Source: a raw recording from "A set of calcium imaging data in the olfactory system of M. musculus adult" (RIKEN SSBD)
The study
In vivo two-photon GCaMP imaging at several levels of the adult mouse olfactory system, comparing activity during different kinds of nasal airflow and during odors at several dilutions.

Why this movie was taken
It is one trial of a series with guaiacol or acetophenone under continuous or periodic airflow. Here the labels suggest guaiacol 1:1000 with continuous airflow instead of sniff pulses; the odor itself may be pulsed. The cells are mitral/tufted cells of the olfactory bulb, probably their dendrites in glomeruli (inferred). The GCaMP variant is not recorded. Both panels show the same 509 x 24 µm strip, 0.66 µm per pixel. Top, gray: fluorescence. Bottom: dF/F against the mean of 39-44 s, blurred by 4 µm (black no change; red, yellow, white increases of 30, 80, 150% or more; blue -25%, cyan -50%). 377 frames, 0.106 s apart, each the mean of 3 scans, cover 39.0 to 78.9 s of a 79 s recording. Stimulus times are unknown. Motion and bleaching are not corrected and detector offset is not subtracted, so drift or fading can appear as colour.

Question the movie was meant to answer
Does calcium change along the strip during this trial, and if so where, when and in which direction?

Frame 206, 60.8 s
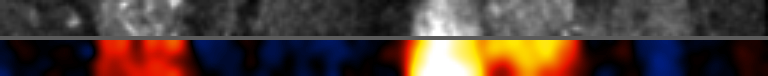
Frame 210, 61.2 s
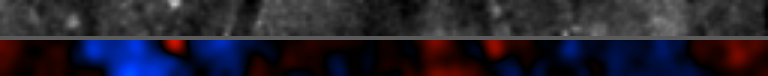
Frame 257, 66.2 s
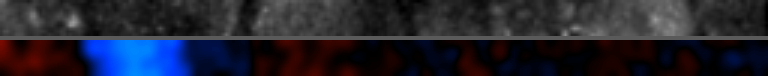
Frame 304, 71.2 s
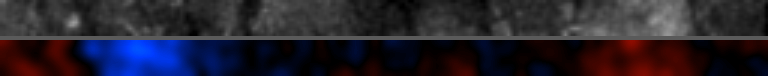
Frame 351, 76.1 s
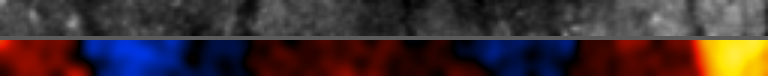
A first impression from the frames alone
Only the fading glomerulus goes silent afterwards: about 30% below rest for seconds, still 10-15% low 17 s later. Frames: the distant tufts' peaks fall from about 130% to 25-30%, and their troughs sink below baseline before the last volley ends. Fluorescence then drops about 30% below rest (62-67.4 s) and recovers slowly. The pair, driven as hard or harder and without fading, dips only about 5% and returns to zero. Inference: suppression does not scale with the preceding calcium load, which argues against a simple afterhyperpolarisation common to all mitral/tufted cells. Because the troughs sink during the odor, a slow suppressive process probably builds there while the drive continues. It could be sensory adaptation reaching spontaneous input, presynaptic inhibition, or local interneurons. The deficit also implies substantial resting calcium activity in this glomerulus. Detector offset is not subtracted, so the true fractional fall may be larger.

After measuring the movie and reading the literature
Some glomeruli fall silent after odor; others don't
In one mouse, an olfactory-bulb glomerulus whose responses to guaiacol pulses faded then lost its resting calcium signal for several seconds in 3 of 3 movies, while a pair that did not fade was spared, and acetophenone at 1:100 silenced both in 3 of 3 movies.

Cause first: it is untested. No sensory-terminal imaging, drug or focus stack exists for this field, and everything below comes from what appears to be one field of one mouse, six movies.

What is seen is a glomerulus that answers ten volleys of guaiacol with shrinking calcium rises and then drops below rest. In 3 of 3 guaiacol movies it ends near -30%, and 44 of 45 sub-blocks take part each time. The pair, whose responses do not fade, shows no lasting drop in the same movies, 0 of 75 blocks. In the main movie the drop returns with a time constant near 13 s. A field-wide event at 73.3 s spoils later values.

The drop looks like near-complete loss of resting calcium. The glomerulus ends at the same absolute level in 6 of 6 movies, matching dark gaps. In the one periodic guaiacol movie its response to artificial sniffs falls from 10.6 to 1.0% and partly returns, while the pair keeps 14-17%. In the one periodic acetophenone movie four regions lose their sniff response while non-responding regions keep theirs. Indicator nonlinearity at low calcium could exaggerate this loss.

Odor decides who is silenced. The pair is spared 6 of 6 times with guaiacol and silenced 6 of 6 times with acetophenone 1:100 (two regions, three movies each), although it carried far more calcium with guaiacol. That argues against an afterhyperpolarisation set by calcium load, as the first reader proposed.

The first reader's 'only the fading glomerulus' does not hold. Two other regions, A2 and R, fade with guaiacol in 3 of 3 movies and are only weakly or partly suppressed. Of 24 fading region-movies 18 reach their floor, and 15 of those define that floor; of 6 non-fading ones none do. Fading is therefore compatible with being necessary, but it is not sufficient.

Motion, focus and bleaching are unlikely: landmarks away from responders move at most 0.3 pixels in all six movies, and neighbours keep their brightness. Frame averaging and blur cannot make a drop confined to one glomerulus for ten seconds.

Adaptation or spike failure in sensory neurons would remove resting and airflow input together and is my preferred inference (55%); presynaptic or intraglomerular inhibition remains open. The nearest opened paper, PMC13066794, already reports M/T glomeruli suppressed for seconds after odor, and PMC8059884 ties M/T suppression to reduced glutamate. What may be left as new is the loss of airflow following and the swap of spared and silenced glomeruli with odor. The source paper could not be read and may show both.

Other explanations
1. Presynaptic (GABA-B) or intraglomerular inhibition lasting seconds. For: could remove resting and airflow input together. Against: must spare the pair with guaiacol and take it with acetophenone. Not excluded. 28%.
2. Afterhyperpolarisation scaling with calcium load. Against: 0 of 6 high-load pair cases and 6 of 6 low-load pair cases silenced. Sole cause under 5%.
3. Lateral inhibition from active neighbours. Against: A stays silent for seconds after the pair is back at baseline. For: A2 and the region at x 590-680 dip during guaiacol, so some surround suppression may exist. 7%.
4. Lingering odor blocking or inversely driving receptors. Against: A is first excited. Not testable; overlaps with the main account. 5%.
5. Motion, focus, bleaching, clipping, detector averaging. Against: a check landmarks, unchanged neighbours, retained structure. Under 3%.
6. Indicator nonlinearity hiding small airflow signals at low calcium. May contribute to the apparent loss of airflow response; cannot explain the drop itself. Not excluded.

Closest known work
Nearest: PMC13066794 (opened by passages): mouse M/T glomeruli; those ON during odor are suppressed for seconds after it; acetophenone among the odors. Same: odor-specific suppression of M/T dendrites lasting seconds. Left as possibly new: loss of airflow locking with it, a common absolute floor, and spared versus silenced status swapping with odor in the same pair. I read passages, not the whole paper.
PMC8059884 (opened): M/T suppression accompanied by less glutamate; adaptation strongest at the highest concentration; mainly during odor.
PMC8474650 (opened): output adapts more than input across pulses.
PMC4585128 (opened): a 30 s odor reduces later responses for minutes through reduced peripheral input.
PMC13116878 (opened): resting glomerular activity driven partly from the nose.
PMC11908152 (opened): non-monotonic M/T responses explained by bulb inhibition.
PMC6666444 and PMC3761593: attempted, not in the open collection.

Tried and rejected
Against my reading: (1) R and A2 fade in 3 of 3 guaiacol movies but are suppressed only 28-31% and 12-26% of their floor range by dF/F (41-70% and 16-22% by gray; the two panels disagree for R). (2) R fades about as much with both odors and has similar load in the two periodic movies (219 and 227), yet reaches its floor only with acetophenone. R's early peaks are display-saturated, so its ratios and loads are limits. (3) The floor for A2, P1, P2 and R is defined by the acetophenone movies, so their match there is circular. (4) P1 undershoots to -20% just after odor in periodic guaiacol, against -17% airflow troughs. (5) My first report said 5 of 5 movies fit a fading-silence rule and that all glomeruli of interest fit; withdrawn. (6) A check gave apparent shifts up to 0.75 px in periodic acetophenone; those windows included a responder edge, and a check with clean landmarks gives at most 0.3 px.
Rejected: motion, duplicate frames, saturation, clipping, bleaching; using 73-79 s for recovery; calibrating true fractional fall from the gray panel.
Excerpting and averaging: 3-scan means and 4 um blur smooth but cannot create a 10 s one-region drop; the acetophenone films end at 68.8 s, so recovery there is unseen.

